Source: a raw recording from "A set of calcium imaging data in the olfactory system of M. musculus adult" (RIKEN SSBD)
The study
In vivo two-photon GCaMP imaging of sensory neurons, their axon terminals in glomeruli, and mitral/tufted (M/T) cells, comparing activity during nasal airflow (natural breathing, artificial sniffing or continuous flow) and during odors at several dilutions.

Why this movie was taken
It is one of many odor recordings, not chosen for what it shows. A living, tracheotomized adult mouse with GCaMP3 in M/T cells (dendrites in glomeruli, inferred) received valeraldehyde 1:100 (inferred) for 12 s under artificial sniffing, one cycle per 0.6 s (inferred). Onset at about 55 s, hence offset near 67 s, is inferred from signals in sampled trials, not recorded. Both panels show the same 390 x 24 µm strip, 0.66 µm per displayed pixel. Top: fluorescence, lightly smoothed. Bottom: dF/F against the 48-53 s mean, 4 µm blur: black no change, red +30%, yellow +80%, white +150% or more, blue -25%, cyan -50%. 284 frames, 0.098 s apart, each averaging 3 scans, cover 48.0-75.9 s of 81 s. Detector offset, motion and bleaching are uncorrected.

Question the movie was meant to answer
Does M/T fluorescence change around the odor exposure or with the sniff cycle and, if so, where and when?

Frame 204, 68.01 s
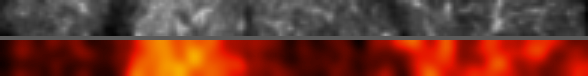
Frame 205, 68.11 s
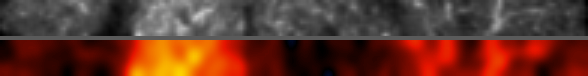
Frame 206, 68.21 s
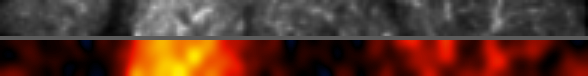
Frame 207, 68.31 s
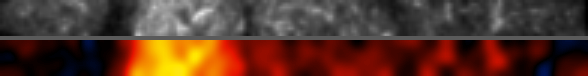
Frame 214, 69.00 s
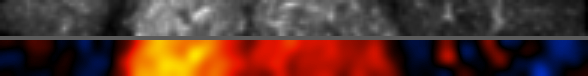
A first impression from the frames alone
Center-left M/T tufts gain calcium just as odor drive to the flanks collapses. Seen: over about 0.9 s the flanks fall from sniff crests to near the mean, while the center-left rises from roughly 43-51% to about 64% at 68.41 s. It is brightest in its core at 68.21-68.31 s, then falls back. Its ripple during odor was also opposite to the flanks'. Slow indicator decay cannot produce a rise. Inference: release from lateral inhibition by short-axon or periglomerular cells, a true odor-off response of its sensory input, or a change in airflow at valve closure. The notes report the same rise in all four recordings, which makes a chance event less likely.

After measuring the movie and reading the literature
One glomerulus core brightens when the odor stops
In one mouse's smell center, the core of one patch of output-nerve dendrites became brighter in the second after an odor ended, just as the outer patches on either side went dark, in all four recordings of the same strip; the cause is untested.

The cause cannot be tested here: there is no sensory-terminal recording, concentration series, blocker or blank valve switch. What can be tested is the brightening itself.

The strip holds four territories of mitral/tufted dendrites. During valeraldehyde the two outer ones beat strongly with each artificial sniff. Center-left starts 0.4-0.6 s later, in four of four recordings. When odor ends, the flanks lose nearly all signal in about a second, yet center-left brightens. In the main movie it goes from about 43% to 62% in display units (core 47 to 74%), peaking 0.89 s after the last flank crest.

The core rise beats every one of about 80 placebo windows in each of four recordings, though by only 2-4 points in two. Averaged over the whole territory this holds in two of four, and in its right third in one of four. By trough-to-peak size, FOV2_5 does not exceed its own ripple. Forecast errors in the negative direction are also as large as the effect in two movies. Correcting for slow indicator decay, the first odor-free cycle tops every odor cycle in four of four, for all decays tried. So the claim is narrowed to the core. Motion is below half a pixel, and averaging or scaling cannot raise one patch while neighbours fall. All four recordings share one strip, animal and odor: this is repeatability, not generality.

My inference is that strong odor both excites this glomerulus and holds it down, and the hold lifts as concentration falls. Neighbours may inhibit it, as a preprint reports for late-activated glomeruli (PMC12236928). Or its sensory input may be blocked or adapted by strong odor; glutamate imaging places most M/T suppression on the input side (PMC8059884). Against a hold, center-left never falls below baseline and does not sag during odor. A true off-input or a brief airflow jolt remains possible.

One argument for lateral inhibition fails. Center-left ripples opposite to the flanks during odor, but keeps that timing, with larger ripple, after flank ripple has shrunk (four of four). Also seen in four of four: center-right, at its lowest at offset, recovers over about 2 s and shifts its beat to match center-left.

Nearest in print are OFF glomerular regions, concentration-dependent inhibition and rebound (PMC3578271), and off-responses of mitral cells (PMC4219419). Left as new is only the combination: an odor-excited tuft core that rises further while its neighbours collapse. The source paper was not found and may plot this trace.

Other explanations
1. True odor-off input without prior suppression: about 12%. For: tied to offset. Against: the territory is already strongly excited by odor and stays high after. Not excluded.

2. Airflow or pressure change at valve closure: about 10%. For: M/T cells here ripple with sniffing before odor. Against: center-left barely ripples in clean airflow (0.2-1.7 points); the right territory's ripple returns to near baseline (about 10 before, 12 after). A brief jolt is not excluded; no blank switch exists.

3. An ordinary sniff crest on a drifting response: about 6%. For: the peak falls near where center-left's own crest is due, and whole-territory jumps in main and FOV2_3 and trough-to-peak size in FOV2_5 are within or near odor-period variation. Against: the core beats all placebo windows in 4 of 4 and drive beats every odor cycle in 4 of 4. Timing may still be sniff-gated.

4. Motion, focus, gain, bleaching, saturation or display processing: about 2%. Averaging three scans, light smoothing and fixed scaling can blunt or rescale the rise, not create one in one territory while neighbours fall. Light from falling neighbours would hide a rise, possibly why the right third lacks it. Axial motion cannot be measured in one plane, but would have to recur at offset in 4 of 4.

5. Slow indicator decay: cannot produce the rise; may prolong the tail.

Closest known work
Nearest: PMC3578271 (passages and one long section opened), two-photon imaging of mouse juxtaglomerular neurons and glomerular regions. Same: OFF responses timed to odor end; 2% of 91 responding glomerular regions were OFF; 8 of 492 ON cells became INHIBITED at higher concentration; 4 of 7 inhibited cells rebounded. Differs: mostly juxtaglomerular cells, synthetic dyes; the passages read do not show one glomerulus excited during odor, then rising further while neighbours collapse. That combination, in M/T tufts, is all that is left as new.

PMC4219419 (passages opened): mitral cells occasionally show off-responses and persistent climbing; none in almost 1000 external-tufted-cell/odor pairs. Differs: single cells, not tufts beside neighbours.

PMC8059884 (passages opened): glutamate input to M/T tufts shows facilitating, adapting and outlasting responses that change with concentration; M/T suppression nearly always accompanies reduced glutamate, with little evidence for lateral inhibition. Favours the input-side form. No offset rise in the passages read.

PMC12236928 (preprint, passages opened): early-activated glomeruli suppress M/T cells of later-activated ones. Fits the late-onset territory and the circuit form. Within-sniff suppression, no offset release in the passages read.

PMC6597857 (one passage): inhalation-linked timing; no offset result seen.

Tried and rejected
Scaling of rise with flank loss: flank loss is nearly constant while the rise varies from 27 to 62. Trough-to-peak size alone: ripple reaches similar size in main and FOV2_5. Six-cycle forecast alone: its negative placebo misses are as large as the effect in main and FOV2_3, so a test without trend fitting, with 79-81 placebo windows per movie, was added; placebo windows overlap, so its fractions are not independent P values. Opposite ripple as proof of lateral inhibition: rejected by its persistence. The first registration script failed on a library option and was rerun. One search was refused because none were left.

